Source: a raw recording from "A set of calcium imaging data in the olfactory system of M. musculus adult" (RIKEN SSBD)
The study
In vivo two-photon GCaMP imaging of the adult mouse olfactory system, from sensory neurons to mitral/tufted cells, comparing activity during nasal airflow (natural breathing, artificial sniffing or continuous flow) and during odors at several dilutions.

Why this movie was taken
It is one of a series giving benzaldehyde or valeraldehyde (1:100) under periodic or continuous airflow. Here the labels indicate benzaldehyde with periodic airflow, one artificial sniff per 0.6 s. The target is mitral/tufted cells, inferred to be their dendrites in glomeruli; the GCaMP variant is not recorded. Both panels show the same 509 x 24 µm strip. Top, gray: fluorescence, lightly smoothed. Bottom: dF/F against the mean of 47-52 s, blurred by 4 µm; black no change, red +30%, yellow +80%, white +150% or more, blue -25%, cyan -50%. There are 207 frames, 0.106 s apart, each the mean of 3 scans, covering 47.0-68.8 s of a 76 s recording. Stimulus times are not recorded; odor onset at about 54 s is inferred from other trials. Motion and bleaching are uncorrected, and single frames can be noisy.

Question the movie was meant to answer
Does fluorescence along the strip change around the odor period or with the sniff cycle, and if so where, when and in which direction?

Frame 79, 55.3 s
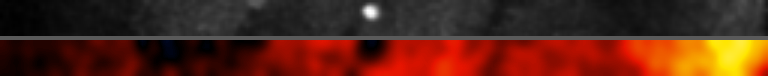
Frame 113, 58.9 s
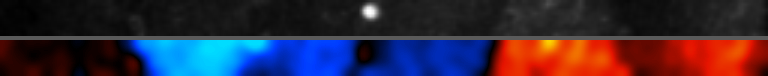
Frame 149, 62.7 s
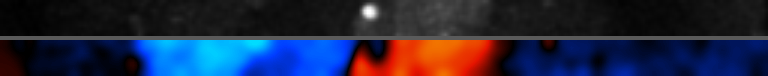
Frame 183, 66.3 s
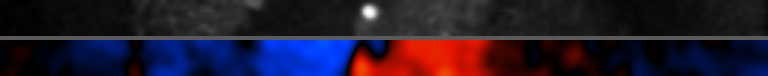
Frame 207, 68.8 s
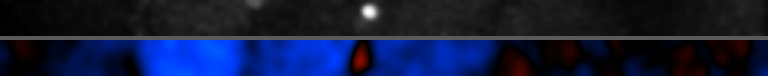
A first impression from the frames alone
A glomerulus that is weak during odor fires its largest bursts only after the inferred odor end. Seen: apart from the first burst (about +80%), this territory is weak or below its mean in most sampled odor frames (56.3-60.7 s). It then fires at 61.2 s and reaches about +120% per sniff at 62.5-63.1 s, about ten times its pre-odor airflow peak of +12%. The bursts shrink to about +42% by 68.5 s. Earlier notes record that a repeat trial shows this and a continuous-airflow trial does not. Inference: this looks like an off-response gated by sniffs. Rebound after inhibition, sensory neurons leaving depolarization block as the concentration falls through their working range, or low residual odor could each produce it. The block idea makes one prediction: a sensitive receptor silenced at 1:100 should respond strongly to weak dilutions.

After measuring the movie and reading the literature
Glomerulus fires hardest after benzaldehyde delivery seems to end
In both of two benzaldehyde trials in one mouse, one glomerulus gave its largest sniff-by-sniff calcium bursts just after the inferred end of the odor, and most neighbours moved to the same new sniff timing; leftover odor at a weaker dose is the likeliest but untested cause.

No stimulus log, odor trace, blank, dilution series or sensory-axon recording accompanies these files, so the cause below is inferred, from one field in one animal.

What is seen: in 2 of 2 benzaldehyde trials with artificial sniffs, one territory fires on all 10 odor sniffs, fading from about +0.9 to +0.4 dF/F, pauses about one second, then gives 13 post-odor bursts. Of these, 12 exceed every late-odor burst and 8 exceed every odor burst, in each trial. The bursts peak near +1.2 and decline over about six seconds. They are about five times, not ten times, the airflow bursts. The pattern is absent in 3 of 3 valeraldehyde trials and in the 1 benzaldehyde trial with continuous airflow.

Could processing have made this? Three-scan averaging leaves 5.6 frames per 0.6 s sniff, so peak heights are slightly underestimated, but the phase shifts of T1, T1b and T2, 0.3-0.4 cycle (about 180-250 ms), exceed one frame. The 47-52 s baseline and blur cannot produce a rise also present in the gray panel. The 21.8 s excerpt of 76 s hides the full recovery. Light spread from this territory was tested and is too small for its right-hand neighbour.

Timing helps choose. Before odor, territories follow airflow at different sniff phases. After benzaldehyde 4 of 6 move and meet a fifth at phases 0.45-0.60; the sixth does not join. After valeraldehyde 0 of 6 move by more than 0.07 in either periodic trial. One shift of the sniff clock leaves a quarter-cycle error. Territories nearly deaf to airflow become sniff-locked.

I infer lingering benzaldehyde, at falling concentration, driving a glomerulus that gives more output at low dose (about 60%). Against it: continuous airflow leaves this glomerulus below baseline after odor, not above; the sixth territory, strongly driven by benzaldehyde, hardly fires after it; two suppressed territories stay low on average; and fading may be adaptation. Those same two territories do not overshoot, which argues against simple rebound. A lasting circuit or sensory after-effect remains possible (about 18%). Depolarization block is neither shown nor excluded.

The nearest opened paper reports OFF responses in 2% of responding glomerular regions (PMC3578271). Rise-then-fall dose curves (PMC11908152), OFF-like mitral/tufted cells (PMC6397952) and odor-evoked phase advance (PMC7378796) are known. What is left is the repeated sniff-locked series and the partial phase alignment. The likely source paper could not be read and may plot both. Decisive tests: photoionization trace at the nostril, dilution series, sensory-axon imaging.

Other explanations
1. Post-inhibitory rebound gated by sniffs, about 12%. For: abrupt restart; T2 troughs to about -0.2; mean about -0.24 in the gap. Against: T2's cycle mean in odor is above baseline; the deeply suppressed T1 and T1b do not overshoot on release (late peaks 0.34/0.28 and -0.03/0.00, against 0.27/0.28 and 0.15/0.12 before odor, and only after seconds); bursts last over 7 s and leave T2's airflow phase (0.92 to 0.51). Needed: intracellular or inhibitory-block recording; not possible here.

2. Sensory-neuron depolarization block as the cause of T2's weakening (compatible with the best explanation), about 25%. For: T1 loses its airflow response for seconds. Against: T2 fires in all 10 odor sniffs, so it is not silenced. Needed: sensory-axon imaging and dilutions; not available in the movies offered.

3. Lasting circuit or sensory after-effect without residual odor, about 18%. For: T2 jumps when T3 and T4 stop; suppression of T1 and T1b outlasts odor; no tonic excitation in movie 80. Against: T4 also stops after valeraldehyde with no T2 bursts; it must explain T3's and the left edge's new locking. Needed: photoionization trace; not available.

4. Sniff-generator reset, about 5%. Tested: the best single shift leaves 0.24-0.25 cycle rms error in the benzaldehyde trials; in valeraldehyde trials the best shift is about zero (error 0.03-0.04). The period stays 0.598 s. A reset in addition to odor cannot be excluded without a log.

5. Light spreading from bright T2 into neighbours. Tested: with T2 even brighter under valeraldehyde, T3 carries 0.01-0.02 and the left edge 0.01 of its modulation, v up to 0.52 and 0.07 after benzaldehyde; T3 and T1 also grow while T2 falls. Rejected for T3 and T1; weaker for T1b at 61-63 s (0.02-0.03 of T2), where bleed could matter.

6. Motion or display artefact, below 2%.

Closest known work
NEAREST: PMC3578271 (opened): two-photon imaging in anesthetized, freely breathing mice; OFF responses in 2% of 91 responding glomerular regions and 3% of responding juxtaglomerular cells, latency following odor duration in the example. Same: calcium rise after odor offset in glomeruli. Differs: bulk dye, no artificial sniffs, no sniff phase in the passages read. What is left as new: a repeated series of sniff-locked post-odor bursts in mitral/tufted signal larger than the late-odor bursts, and the partial phase alignment of neighbours, in one field.

PMC11908152 (opened): mitral/tufted glomeruli, benzaldehyde among the odors; nearly half rise then fall with concentration, more so in sensitive ones, modelled by inhibition; it says the drop is not rapid adaptation. Gives the rule needed here. Differs: static concentrations; no off-bursts in the passages read.

PMC6397952 (opened): some mitral/tufted cells respond to concentration decrements between sniffs, like OFF cells. Differs: spikes, no glomeruli.

PMC7198493 (opened): OMP-lacking sensory neurons are silenced by sustained depolarization and then recover; OMP-carrying ones largely keep firing. Supports block mainly in mutants.

PMC7378796 (opened): sniff-locking and odor-evoked phase advance in putative mitral cells; so phase advance with odor is known. No post-odor alignment in the passages read.

PMC4672005 (opened) only cites Patterson et al. 2013 on odor afterimages in the bulb, not opened.

PMC8059884, PMC13116878, PMC7335155 (opened): no matching off-response in the passages searched.

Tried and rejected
'About ten times' rejected; about 5x airflow burst height. 'Weak or below mean in most odor frames' is partly trough sampling. My earlier wording that all neighbours collapse onto one phase was too wide: 4 of 6 move, T0 stays, T4 does not join. Motion, saturation and copied-trial explanations rejected: drift at most about 0.6 µm, saturated fraction of T2 0.0, the two T2 traces correlate at 0.991 but differ in values and body position. Global clock shift and light bleed tested and inadequate. The bright body's movement as an independent sniff clock was too weak or odor-contaminated in several epochs; its vertical phase in benzaldehyde trials stayed about constant (0.57-0.58 to 0.51-0.52).

